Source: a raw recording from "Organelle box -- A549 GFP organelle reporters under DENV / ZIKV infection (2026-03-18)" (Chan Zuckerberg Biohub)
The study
Live A549 human lung adenocarcinoma cells, each well carrying one GFP-tagged organelle marker, were imaged in 3D every 6 hours on a spinning-disk confocal, in dengue-infected, Zika-infected and two uninfected wells.

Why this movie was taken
It is one of 9 dengue fields (well C6) with GFP-tagged RAB11A, a marker for recycling endosomes; 9 Zika fields (D6) and 18 uninfected fields (A6, B6) share its layout and fixed contrast. Nobody chose it for what it shows. Left: GFP, a maximum projection that may not span the cells' whole depth, reduced in size, gamma 0.7; the brightest parts can saturate. Right: label-free phase reconstructed from brightfield, one plane. There are 4 frames, at 0, 6, 12 and 18 h after the first; filming began a few hours after virus was added, dose not given. 0.353 µm per pixel. No channel reports which cells are infected. Cells can move, divide or detach unseen between frames. No correction for bleaching, drift or focus was added. Fields of one well may overlap and are not independent replicates.

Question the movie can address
Do the amount and distribution of the RAB11A signal, and the cells' shape and number, change over 18 h in the dengue-exposed well, and does any change differ from uninfected fields?

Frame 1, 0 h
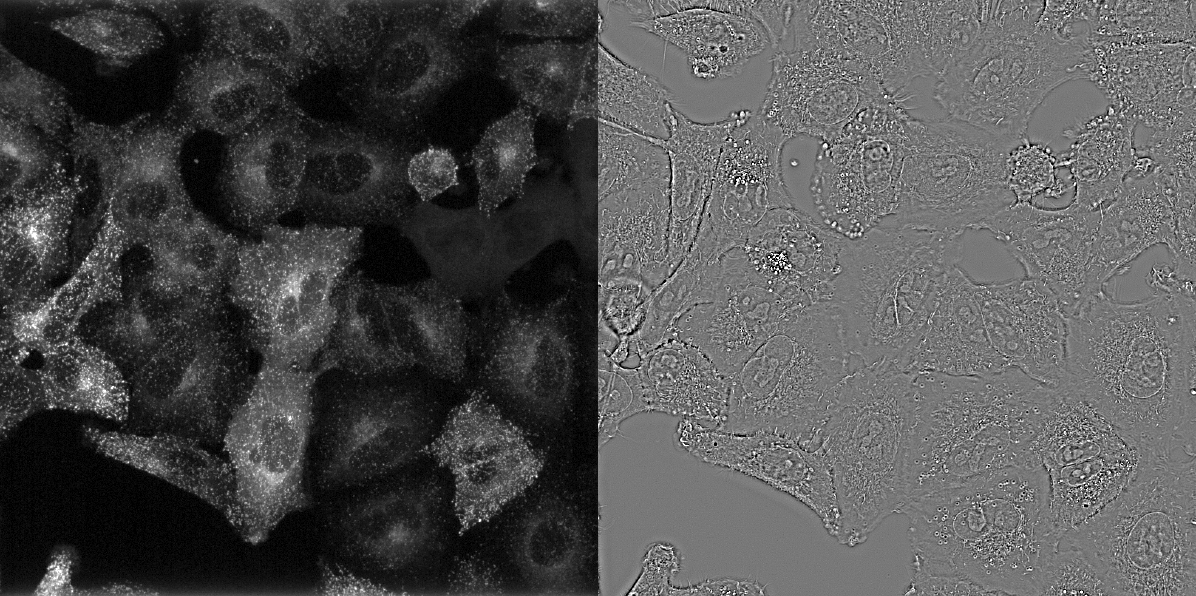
These A549 lung epithelial cells are running their slow recycling route: RAB11A, a small GTPase, in its GTP-bound form recruits motors and tethers to vesicles that return internalized receptors and membrane to the surface. In many cell types these vesicles cluster near the microtubule-organizing centre and travel outward on microtubules. That arrangement is visible here, with hundreds of RAB11A puncta scattered to the cell margins and a denser patch beside many nuclei, which are themselves largely free of signal. A few patches are compact foci, and one bright cell holds its patch between two nuclei. A diffuse haze probably includes cytosolic RAB11A and out-of-focus vesicles.

Marker level varies widely between neighbours, and two adjoining cells between gaps show faint, smooth signal with almost no puncta; differing expression of the tagged protein is a likely reason. Most cells are spread in a nearly continuous sheet with cell-free gaps, and phase shows nuclei with nucleoli and granular cytoplasm. One compact, round, RAB11A-bright cell is joined by a short strand to a small, spread, punctate neighbour; the two are probably newly divided sisters, though a detaching or dying cell is possible.

Dengue enters by endocytosis, replicates on ER membranes and leaves by secretion. In Vero cells some dengue strains also pass through RAB11 recycling endosomes on the way in, while another uses late endosomes [PMC3436767], so infection could draw on recycling directly. A few hours after virus addition, nothing here identifies an infected cell. This frame is the baseline for later change, and attributing such change to virus requires the uninfected fields.

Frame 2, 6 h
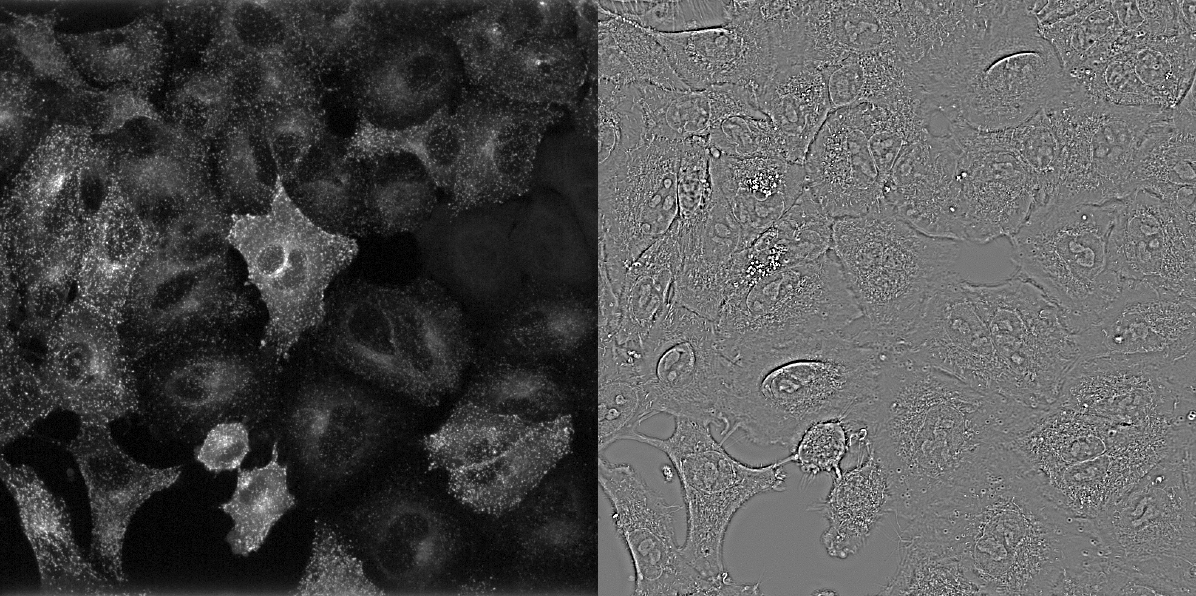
The sheet is still remodelling and probably still dividing, while its recycling system stays organised much as before. Cells have spread into several gaps, and near the largest one they now extend tapered protrusions into open space. The broad, hazy RAB11A-bright cell beside that gap is gone. In its place sit two smaller bright cells, one compact and one angular, joined by a short strand in phase; they are probably its daughters respreading after an unseen division, though retraction plus migration could give the same picture.

The compact cell seen at 0 h also has no rounded counterpart now, and spread, punctate cells occupy its area. This favours late division over death, without proving it.

The bright cell with two nuclei has drawn in its margins, and the RAB11A patch that already lay between those nuclei at 0 h has tightened into a sharp crescent, probably gathered near the centrosomes. Two nuclei in one undivided outline at both times suggest a binucleate cell rather than a division in progress. Elsewhere, scattered puncta, juxtanuclear patches and a few compact foci persist, and the two faint cells remain faint. No shared redistribution points to infection; one cell's tighter cluster cannot.

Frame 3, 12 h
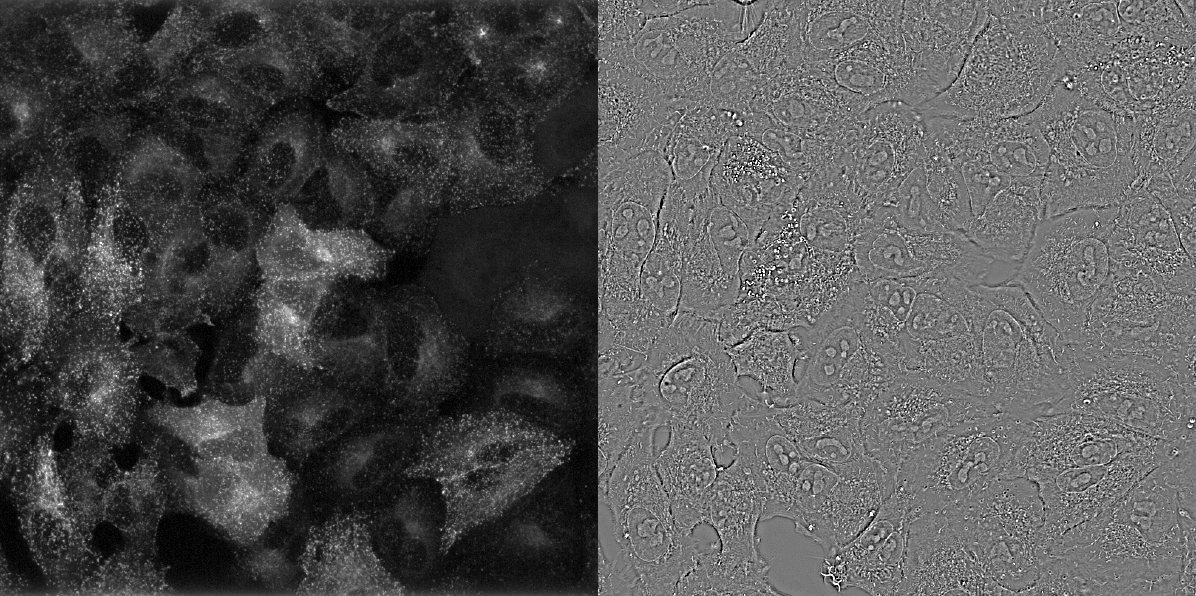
The cells keep closing the sheet, and RAB11A recycling compartments reorganise as pairs of cells separate and spread. The two small bright cells at the largest gap have flattened into broad, abutting neighbours, each with one nucleus, that fill much of it. This strengthens the daughter-cell reading, although the division itself was never seen.

The bright cell with two nuclei is now probably two cells, with well-separated nuclei, a juxtanuclear RAB11A patch in each and a punctate seam between them. Because both nuclei shared one outline at 0 and 6 h, slow abscission is an unlikely explanation; a division of that cell since 6 h, or two overlapping cells moving apart, fits better.

In a few cells at one edge of the field, RAB11A forms compact bright spots beside nuclei, probably around centrosomes. Such spots were already there at 0 and 6 h, and uninfected fields show them from their first frame, so they look like ordinary A549 organisation. Elsewhere, a small, ragged-edged cell borders newly opened clefts where one flat cell lay at 6 h; it could be retracting, or be a newly divided cell respreading beside its flatter sister. Most cells keep scattered puncta and the faint region stays faint, so no sheet-wide RAB11A change or widespread cell loss points to infection.

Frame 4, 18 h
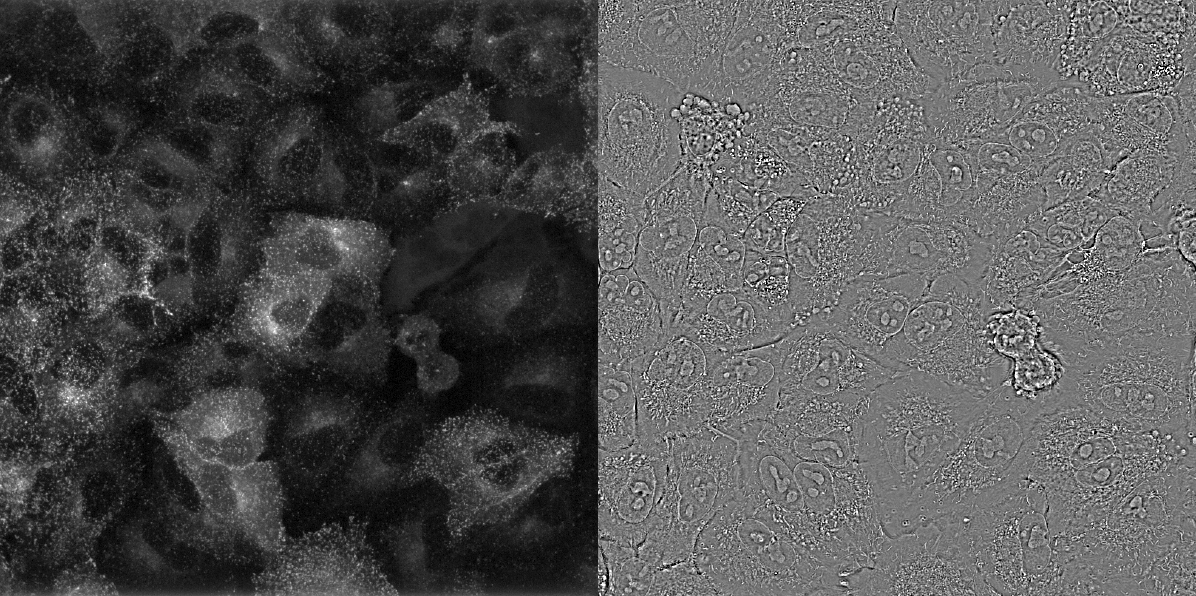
The sheet is still proliferating and sealing its gaps, now with the clearest sign of division so far. Two rounded lobes, each about 16 µm across and joined at a waist about 8 µm wide, are probably a cell in cytokinesis whose furrow has not closed to a thin bridge. They stand where one of two flat, moderately RAB11A-labelled neighbours lay at 12 h; that cell's nucleus is gone, so it is the probable mother. RAB11A puncta occupy both lobes without clear enrichment at the waist. In other cells, RAB11 and its effector FIP3 move into the furrow and later the midbody for abscission [PMC3310825]. The surface is blebbed, so a dying doublet is possible.

The clefts around the ragged cell and the largest gap are now mostly covered. The RAB11A-rich cells beside them have broadened, dispersing their puncta around signal-poor nuclei, and one sends fine, branched, RAB11A-positive processes over or between neighbours, perhaps protrusions or retraction fibres. The pair at the former gap stays abutted, with RAB11A outlining part of their border.

One cell in phase is now edged by rounded blebs without strong RAB11A signal, probably dying. A single such cell cannot be assigned to dengue. Scattered puncta and juxtanuclear patches persist, and no sheet-wide shift is evident by 18 h. Loss of fine punctate contrast since 0 h is modest, about 14%, and uninfected fields lose 8 to 16% as they fill, so crowding or focus explains it without virus.

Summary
These A549 cells recycle internalized receptors and membrane through RAB11A vesicles, which in many cells gather near the centrosome and travel along microtubules. At 0 h, puncta reached the cell margins, and many nuclei had a denser patch beside them. This layout persisted while the sheet filled in, from about 82% covered to about 99%. By 6 h, two small RAB11A-bright cells sat at the largest gap; by 12 h they had flattened into abutting neighbours, probably daughters respreading after an unseen division. A bright cell with RAB11A gathered between two nuclei at 0 and 6 h appeared as two cells by 12 h, each with its own patch. At 18 h, two rounded lobes joined at a broad waist had replaced a flat cell and were probably in cytokinesis, one blebbed cell was probably dying, and almost no open substrate remained. Local clustering changed with division and spreading, but most cells kept their recycling compartments dispersed.

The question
This movie answers it partly. Cells clearly spread into gaps, and recognisable nuclei rose by eye from roughly 35 to over 50; division probably contributes, but migration across the field edge and nuclei outside the phase plane make this approximate. RAB11A distribution shows no sheet-wide shift, only local changes: the crescent that tightened at 6 h, the separated patches at 12 h, and fine processes at 18 h. Mean RAB11A signal over the covered area fell about 6% from 0 to 18 h, and fine punctate contrast about 14%. Three uninfected fields from two wells also filled in; their signal changed by +6, −15 and −14%, and their punctate contrast fell by 8 to 16%. Two other dengue fields lost 2 and 4% of signal. On these coarse measures this field is not distinguishable from uninfected ones, but fields are few, not independent, and uncorrected for bleaching, focus or starting density. Nor does this exclude an effect of dengue, because infected cells are not identified and might be few.

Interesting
First, one RAB11A-bright cell in the sheet appears to keep two nuclei from 0 to 18 h, with puncta around and between them. It could be a binucleate cell left by failed cytokinesis, or two abutting or overlapping cells, since a RAB11A seam runs between the nuclei and at 6 h extends across the cell. I am confident of the two nuclei, less of the single cytoplasm. Membrane and DNA dyes with 3D stacks would decide.

Second, compact RAB11A spots lie beside nuclei in a few cells in every frame from 0 h. They may mark vesicles gathering at centrosomes. Uninfected cells show similar spots from the first frame, so they need not involve dengue. Why only some cells have them is open; centrosome and cell-cycle reporters, imaged every few minutes, would test a link to cell-cycle stage.

Third, a faint, smooth-signal region, two adjoining cells at 0 h, persists throughout, while neighbouring cells have bright puncta. Its fine punctate contrast stays about a quarter of that in the bright two-nucleus cell. Probably these cells express little tagged RAB11A; weaker vesicle recruitment is possible. The persistence is clear, the cause uncertain. Antibody staining for total RAB11A and a transferrin-recycling assay would separate these.

